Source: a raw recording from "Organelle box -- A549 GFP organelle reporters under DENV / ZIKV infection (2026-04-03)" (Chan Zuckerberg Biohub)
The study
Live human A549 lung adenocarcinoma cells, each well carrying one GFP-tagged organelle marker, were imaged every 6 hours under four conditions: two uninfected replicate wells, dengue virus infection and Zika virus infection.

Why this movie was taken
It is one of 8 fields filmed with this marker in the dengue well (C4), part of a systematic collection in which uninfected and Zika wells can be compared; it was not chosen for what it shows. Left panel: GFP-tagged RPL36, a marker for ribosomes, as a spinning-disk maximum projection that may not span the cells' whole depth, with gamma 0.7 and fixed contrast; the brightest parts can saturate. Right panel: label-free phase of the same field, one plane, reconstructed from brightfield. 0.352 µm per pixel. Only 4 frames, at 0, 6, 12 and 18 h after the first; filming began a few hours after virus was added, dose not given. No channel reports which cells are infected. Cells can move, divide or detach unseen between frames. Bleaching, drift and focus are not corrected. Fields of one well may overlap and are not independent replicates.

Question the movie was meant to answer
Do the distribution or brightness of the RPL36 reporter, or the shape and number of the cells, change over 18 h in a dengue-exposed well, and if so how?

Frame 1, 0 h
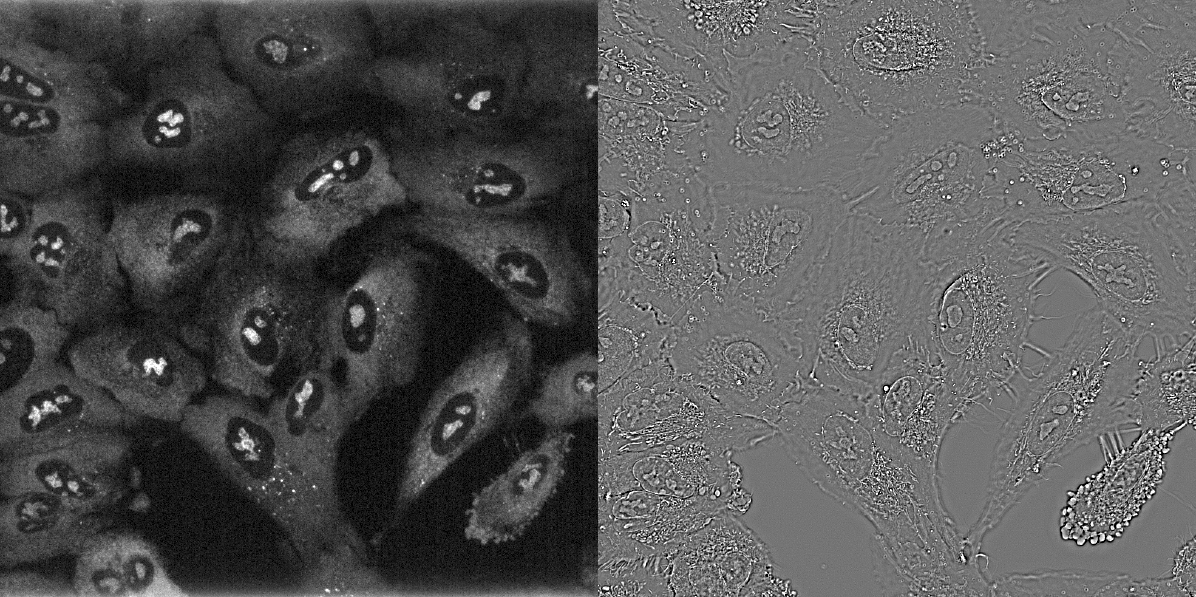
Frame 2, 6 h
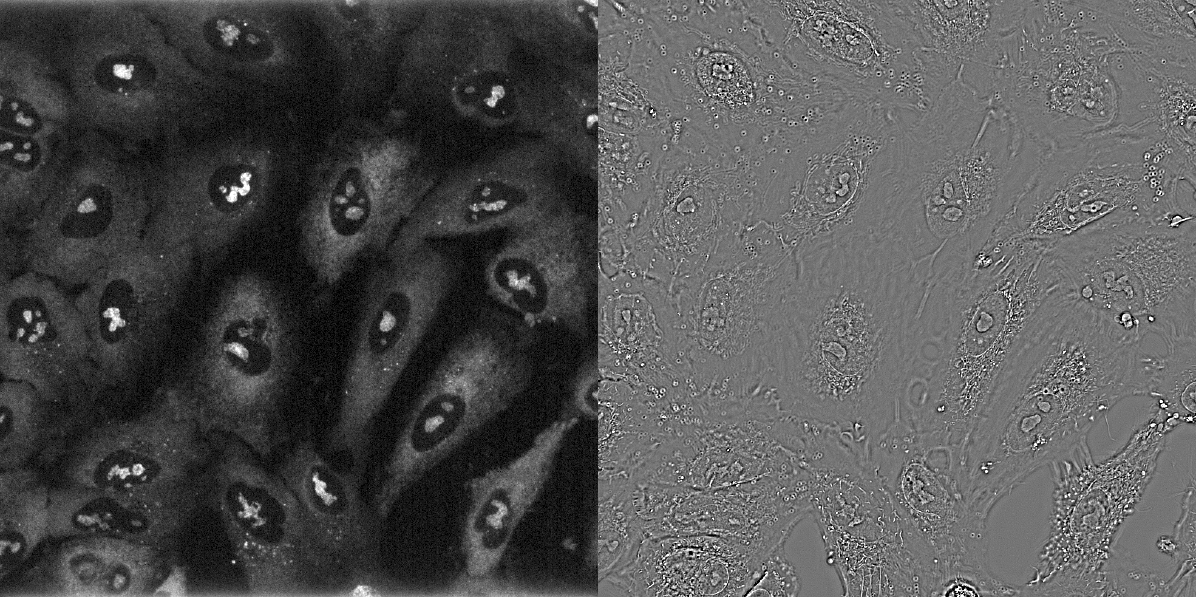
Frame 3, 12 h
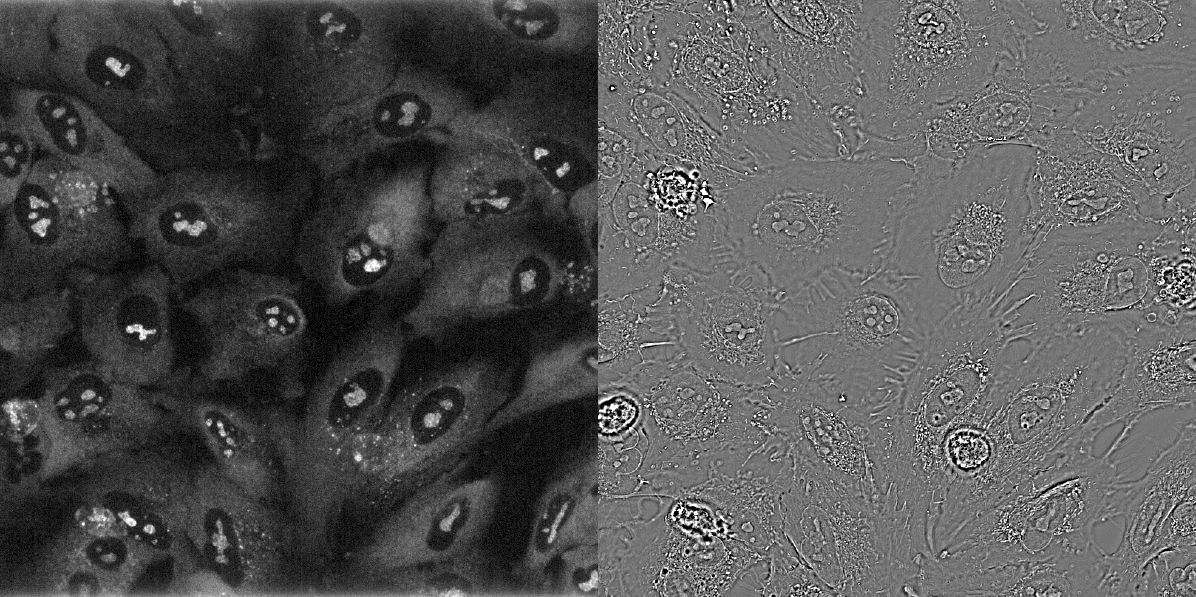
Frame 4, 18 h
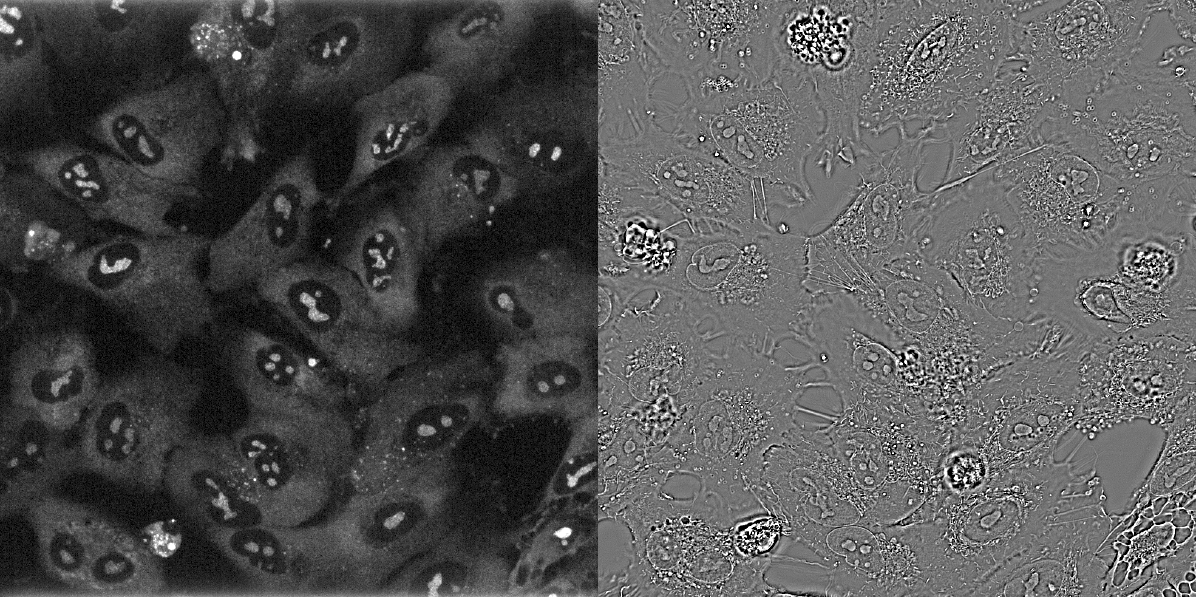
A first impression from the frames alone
One attached cell is filled with large vacuoles, with ribosome-bearing cytoplasm reduced to thin strands. Phase shows a honeycomb of rounded compartments, and RPL36 is confined to the septa between them. No cell in the earlier frames looks like this, so either it vacuolated within about 6 h or it entered the field already vacuolated. It is still spread, unlike the compact bodies, so it may represent a different route to death or damage. Swollen ER, endosomes or macropinosomes could each produce it. Paraptosis-like vacuolation is known for Zika in other work, but a single uninfected stressed cell could look the same.

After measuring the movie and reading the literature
Honeycomb-vacuolated cells appear in the dengue well
At 18 hours, four attached cells in two fields of the dengue-exposed well were packed with bubble-like compartments low in ribosome signal; no clear example was found in two uninfected and two Zika fields, but whether dengue caused it is untested.

What is untested comes first: no measurement here shows that these cells are infected, what their vacuoles are, or whether the cells die. Those need viral-antigen staining, ER and endolysosome markers, faster imaging and replicate wells.

What is seen is solid. At 18 h a spread cell at the lower-right edge of the dengue field is filled with closed compartments, bright-walled and dark inside by phase, with matching dim areas in RPL36-GFP. Measured lumens have a median diameter near 2.7 µm, up to 4.4 µm, and GFP about 13% lower than at the walls. Maximum projection would tend to fill such holes, not make them.

The first description needs two corrections. RPL36 is not limited to strands: a granular patch beside the nucleus is about twice as bright as the vacuolated zone, though thickness could contribute and one DENV_8 patch is dimmer than its neighbour. And the cell is not alone: another field of the same well has one such cell at 12 h and three at 18 h, making four at 18 h in two dengue fields. I saw no clear case in two uninfected and two Zika fields, although two small ambiguous sites, one Zika and one uninfected, were not enlarged.

The numbers support this only in part. A cluster detector flagged no comparison frame (0 of 16) but was tuned after viewing, missed one vacuolated cell and flagged debris. Two earlier detectors failed. GFP ratios, diameters and correlations overlap with ordinary cells; the closed honeycomb pattern carries the distinction.

Because the main field was selected for this feature, independent support is one dengue field of one against none of four, from a single dengue well. I put a dengue-associated cause at about 55% and a virus-independent or well-specific cause at about 40%. Absence from the Zika fields is awkward, since vacuolation is better documented there, but two fields cannot establish a difference.

The record has no paper. The nearest work opened is a review reporting ER-derived vacuoles and paraptosis-like death with Zika (PMC6971992). Zika and dengue also gather ER into perinuclear replication compartments (PMC10754076), but normal cells here have an organelle-rich perinuclear zone too, so equating the patch with such a compartment is inference. What remains new is small: a paired ribosome-marker and phase view of honeycomb vacuolation in a few cells of a dengue-exposed A549 well. I found no report of that in limited searches. The cheapest next test is blind scoring of the archive's ER (NCLN) and lysosome (LAMP1) wells.

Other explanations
1. Virus-independent stress or a property of well C4 (density, medium, clone, rare background): about 40%. For: one dengue well, no infection label, few comparison fields. Against: no clear case in four fields of three other wells.
2. Macropinosome or endolysosome swelling: a rival for vacuole identity, compatible with either cause. For: smooth, phase-dark, low-RPL36 lumens fit. Against: nothing in these data. RPL36 cannot tell ER walls from cytosol between any vacuoles.
3. Lipid droplets, gaps between fibres or cells, or an imaging artefact: together about 5%. Against: lumens are dark rather than bright (polarity argument is an inference); closed compartments ring the nucleus in DENV_8; two modalities agree beside sharp normal cells.
Raw-data processing: maximum projection tends to fill holes with signal from other depths, so it would weaken rather than create GFP holes matching phase; it can also distort the patch/zone ratio, since a thicker perinuclear region looks brighter. Phase is one reconstructed plane with bright/dark edge effects, so wall brightness and diameter are approximate. Gamma was inverted; no temporal averaging is known. The GFP panel has a bright border at the bottom edge near this cell; the DENV_8 cells include ones well away from it. Excerpting matters: four frames and an edge-cut cell hide onset and fate.

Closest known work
Nearest opened: PMC6971992 (passages), a review of Zika and the ER reporting extensive ER-derived vacuoles and paraptosis-like death, citing Monel et al. 2017 EMBO J (original not found or opened). Same: massive vacuoles in a flavivirus setting, by time-lapse. Differs: Zika, with origin and death established there. Left as new: only the sighting in a dengue-exposed A549 well with RPL36 and phase together.
PMC10754076 (passages): Zika and dengue gather ER into perinuclear main replication compartments of 50-300 µm². Same: perinuclear zone. Differs: viral proteins stained there; no vacuoles in passages read.
PMC11496782 (passages): unstained phase of Japanese encephalitis virus in Vero cells; dark oval perinuclear structures resembling convoluted membranes. Differs: no honeycomb in the section read.
PMC8121593 (abstract only): dengue exposure vacuolates monocytic phagocytes. Differs: blood phagocytes, no further virus replication.
PMC7697661 (abstract only): vacuoles in Zika-infected neural progenitors.
PMC4329815 (abstract only): macropinosome-derived vacuolation, the main rival identity.

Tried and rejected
Measurements that went against the reading or were uninformative:
- First detector: hundreds of hits in every movie, controls included; rejected.
- Second detector: found 3-5 objects in the main field at 18 h but 0-1 in DENV_8, missing most obvious vacuoles, with 1-2 hits in Zika at some settings; rejected.
- Third detector: settings chosen after viewing; missed one of four vacuolated cells at 18 h; flagged debris. Raw hits at 18 h: dengue 61 and 57, uninfected 10 and 9, Zika 20 and 10. ZIKV_7 also rose with time (4, 9, 12, 20).
- Lumen/wall GFP: vacuolated boxes 0.72-0.89; ordinary boxes 0.79 (n=6), 0.90, 0.94, 1.01. Overlap; nuclei were not masked. Diameters overlap too.
- Phase-GFP correlation: one honeycomb box and one Zika box both 0.14.
- Ambiguous sites: a few rounded dark profiles at the bottom-left edge of ZIKV_7 at 18 h, and a bubbly object at the top right of uninfected1_8 at 6 h, neither enlarged. Uninfected 12 h frames were seen as overviews plus one crop only. So zero means no clear case.
- Phase correlation found no field overlap, but successive frames did not register either, so it is not informative.
- Folders other2 and other8, never opened by me, were on disk; a check computed their brightness and correlations, and views of other2, other7 and other8 were refused. other2 and other8 are not evidence here; other7 was opened properly at a check.
Correction to my first draft: the detector missed the upper-middle, not the upper-right, DENV_8 cell.

